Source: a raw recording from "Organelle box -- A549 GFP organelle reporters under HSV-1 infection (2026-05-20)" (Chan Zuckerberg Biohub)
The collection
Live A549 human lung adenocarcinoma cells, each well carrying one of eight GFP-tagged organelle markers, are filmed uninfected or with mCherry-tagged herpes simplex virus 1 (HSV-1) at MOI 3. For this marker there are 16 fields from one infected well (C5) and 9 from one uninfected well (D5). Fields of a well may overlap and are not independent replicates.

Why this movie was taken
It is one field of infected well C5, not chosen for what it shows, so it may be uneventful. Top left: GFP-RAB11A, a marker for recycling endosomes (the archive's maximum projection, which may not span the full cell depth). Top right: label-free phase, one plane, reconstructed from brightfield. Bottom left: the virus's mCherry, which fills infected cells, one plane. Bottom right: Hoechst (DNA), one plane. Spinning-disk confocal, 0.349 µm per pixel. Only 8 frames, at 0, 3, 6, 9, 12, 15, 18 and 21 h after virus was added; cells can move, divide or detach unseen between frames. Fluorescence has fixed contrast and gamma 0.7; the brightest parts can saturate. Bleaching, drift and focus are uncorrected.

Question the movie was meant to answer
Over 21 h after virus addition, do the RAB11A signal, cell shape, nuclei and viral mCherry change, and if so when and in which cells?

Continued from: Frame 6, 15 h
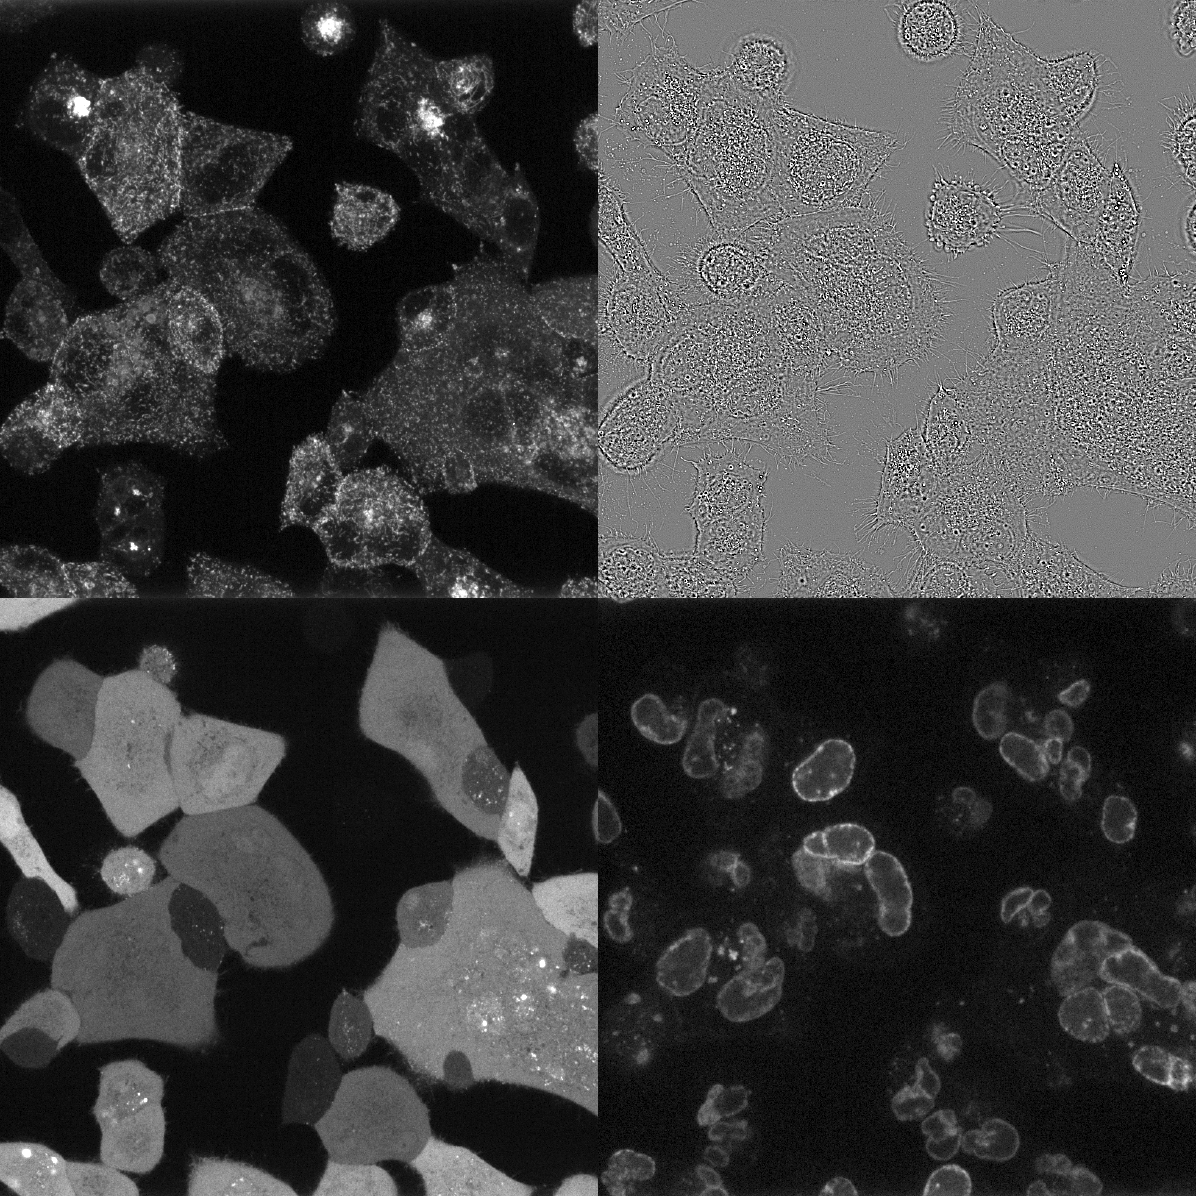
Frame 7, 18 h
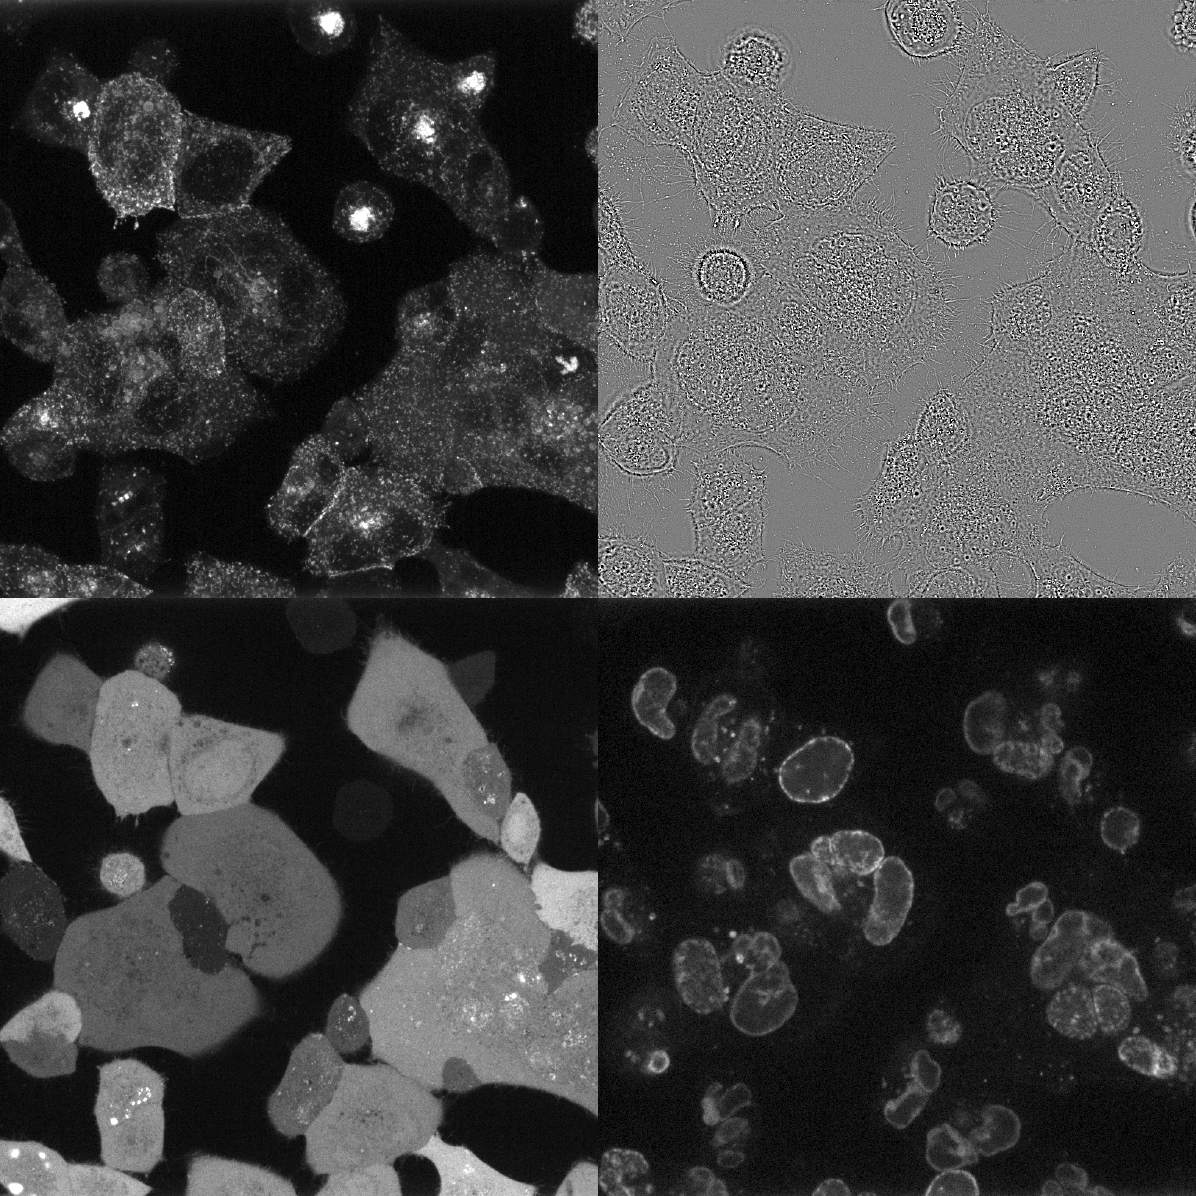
The latest starters are advancing in viral expression, and their RAB11A compartment now collapses. The former square cell, now a sphere, brightens from the faint mCherry it had at 15 h, and its puncta have condensed into one intense mass. The small cell beside the upper-right cell brightens as its ring of RAB11A becomes a compact mass, and the round top cell keeps its mass as its own mCherry rises. In these cells the collapse follows or accompanies the first detectable mCherry within about 3 h. Dynein-driven gathering or stalled recycling could explain it. Rounding is not required, because the small cell is angular. The central syncytium, with stronger mCherry, stays largely dispersed, and the first keeps only a loose perinuclear gathering.

In the left syncytium large, rounded RAB11A-positive bodies have multiplied into a cluster, and a few appear in the central one, perhaps swollen recycling endosomes or membranes used for envelopment.

Hoechst rims in some nuclei of the first, left and upper-right syncytia now look speckled, either further chromatin rearrangement or a plane grazing the nuclear surface.

In the lower cluster, mCherry rises sharply in the dimmer cell, and RAB11A sharpens along its border with its neighbour, as it had at the triangular cell's borders, perhaps membrane delivered to contacts. mCherry-excluding spaces enlarge in the triangular cell and multiply in the central syncytium, probably vacuoles. The fused upper-left cell pulls back to a ragged edge, losing about a fifth of its area, while the left syncytium spreads outward, so late infection does not always mean retraction.

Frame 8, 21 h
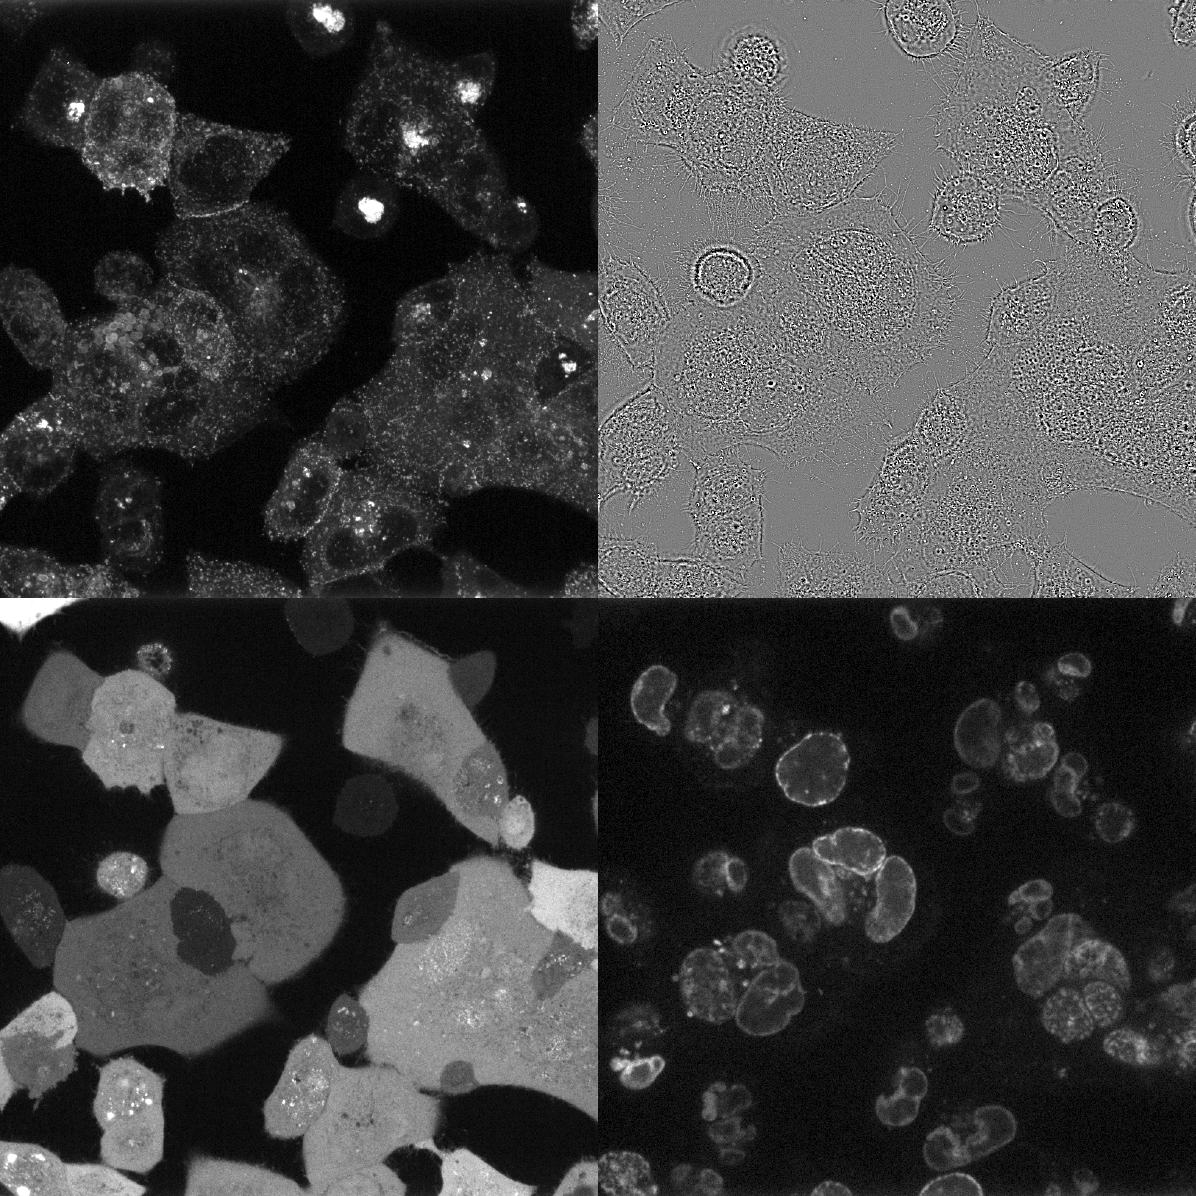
Infection is settling into a late state in which the cells keep remodelling but mostly stay attached, with no obvious wave of lysis. mCherry changes by less than about a tenth in most established expressers, while later ones still climb by roughly half: the left cell of the lower cluster, the former square cell and the small cell near the upper right. Sharp mCherry steps still separate the dim cell from the syncytia beside it, so prolonged contact has not fused them.

The former square cell has partly respread yet keeps its intense RAB11A mass. The collapse therefore outlasts rounding and is probably sustained by gathered or stalled recycling membrane. In the first syncytium the opposite happens: its perinuclear gathering fades into scattered puncta and a few bright clumps. In the lower cluster, the RAB11A border line has thinned to a dotted trace while perinuclear clumps have coarsened, so any delivery to that contact has slackened.

The fused upper-left cell goes on contracting, losing a further seventh or so of its area and bringing its nuclei together, while its mCherry brightens only slightly. The small oval cell beside the first syncytium shrinks and rounds up, while the granular sphere above the upper-left group develops a more hollow mCherry interior, possibly degeneration.

The larger mCherry-excluding spaces in the central syncytium have mostly disappeared, while those in the triangular cell have enlarged. If they are vacuoles, they turn over differently in the two cells.

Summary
RAB11A normally helps return internalised membrane to the cell surface. In this sheet, HSV-1 took over cells asynchronously while that compartment and the cell borders were reorganised. At 3 h one cell already carried very faint mCherry. By 6 h several cells expressed the reporter plainly, many had contracted, and that first cell had probably merged with two neighbours into a syncytium, most likely through viral glycoproteins. By 9 h expression covered much of the field and further multinucleate bodies had probably formed at the centre, left and upper right; most late starters were expressing by 15 h. From 9 h, infected nuclei increasingly showed Hoechst at their rims, as expanding replication compartments probably pushed host chromatin outward. RAB11A lay gathered beside the first syncytium's nuclei at 9–18 h and had loosened by 21 h. In single cells and in the multinucleate upper-right cell it collapsed into intense masses between 12 and 18 h, which persisted to 21 h. The main syncytia stayed spread, one fused upper-left cell contracted from 18 h, and no broad lysis followed.

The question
The movie answers this largely, for one field. mCherry is barely detectable in one cell at 3 h, plain in several at 6 h, in much of the field by 9–12 h, and in late starters at 12–15 h. Cell-covered area falls from about 83% at 3 h to 71% at 6 h and 57% at 9 h, then levels off, including around cells with little or no mCherry. A second field of this well also lost cover, whereas two uninfected fields gained it, so retraction goes with infection rather than time in culture. Rimmed nuclei are clear at 9 h; from 18 h some look speckled instead. Lobed nuclei were already present at 0 h and also occur uninfected. RAB11A signal over the whole field falls by about half, partly through lost cover, but does not fall in the uninfected fields, which argues against bleaching alone. Compact masses appear from 12 h, notably in the upper-left, upper-right, top and former square cells, while the central, left and first syncytia end largely without them. One infected well, one uninfected well and 3 h gaps still leave mechanism unsettled.

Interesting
1. RAB11A collapses in dim, late-expressing cells within about 3 h of their first detectable mCherry, yet not in some much brighter cells. Fusion does not explain the difference, because the multinucleate upper-right cell collapses too. Infection stage, centrosome organisation or starting RAB11A level might. The pattern is clear, its cause uncertain. Align cells by mCherry onset across infected and uninfected fields, then combine transferrin recycling with centrosome staining and dynein inhibition.

2. A dim cell wedged between syncytia keeps sharp mCherry borders from 15 to 21 h. It may lack fusion receptors or effective glycoprotein contact. I am fairly sure it stays separate, but not why. Test with membrane dyes, nectin-1 and gD staining, and mixed cells carrying different cytosolic labels.

3. The left syncytium, with two large nuclei at 9 h and three by 12 h, gathers large, rounded RAB11A-positive bodies that are evident at 15 h and clustered by 18–21 h. These could be swollen recycling endosomes or membranes used in viral envelopment, since HSV-1 has been reported to wrap in recycling endocytic membrane and to depend on Rab11 for it (PMC8262985); GFP aggregates are also possible. Confidence is moderate. Test with capsid and glycoprotein staining, endocytic tracers and correlative electron microscopy.

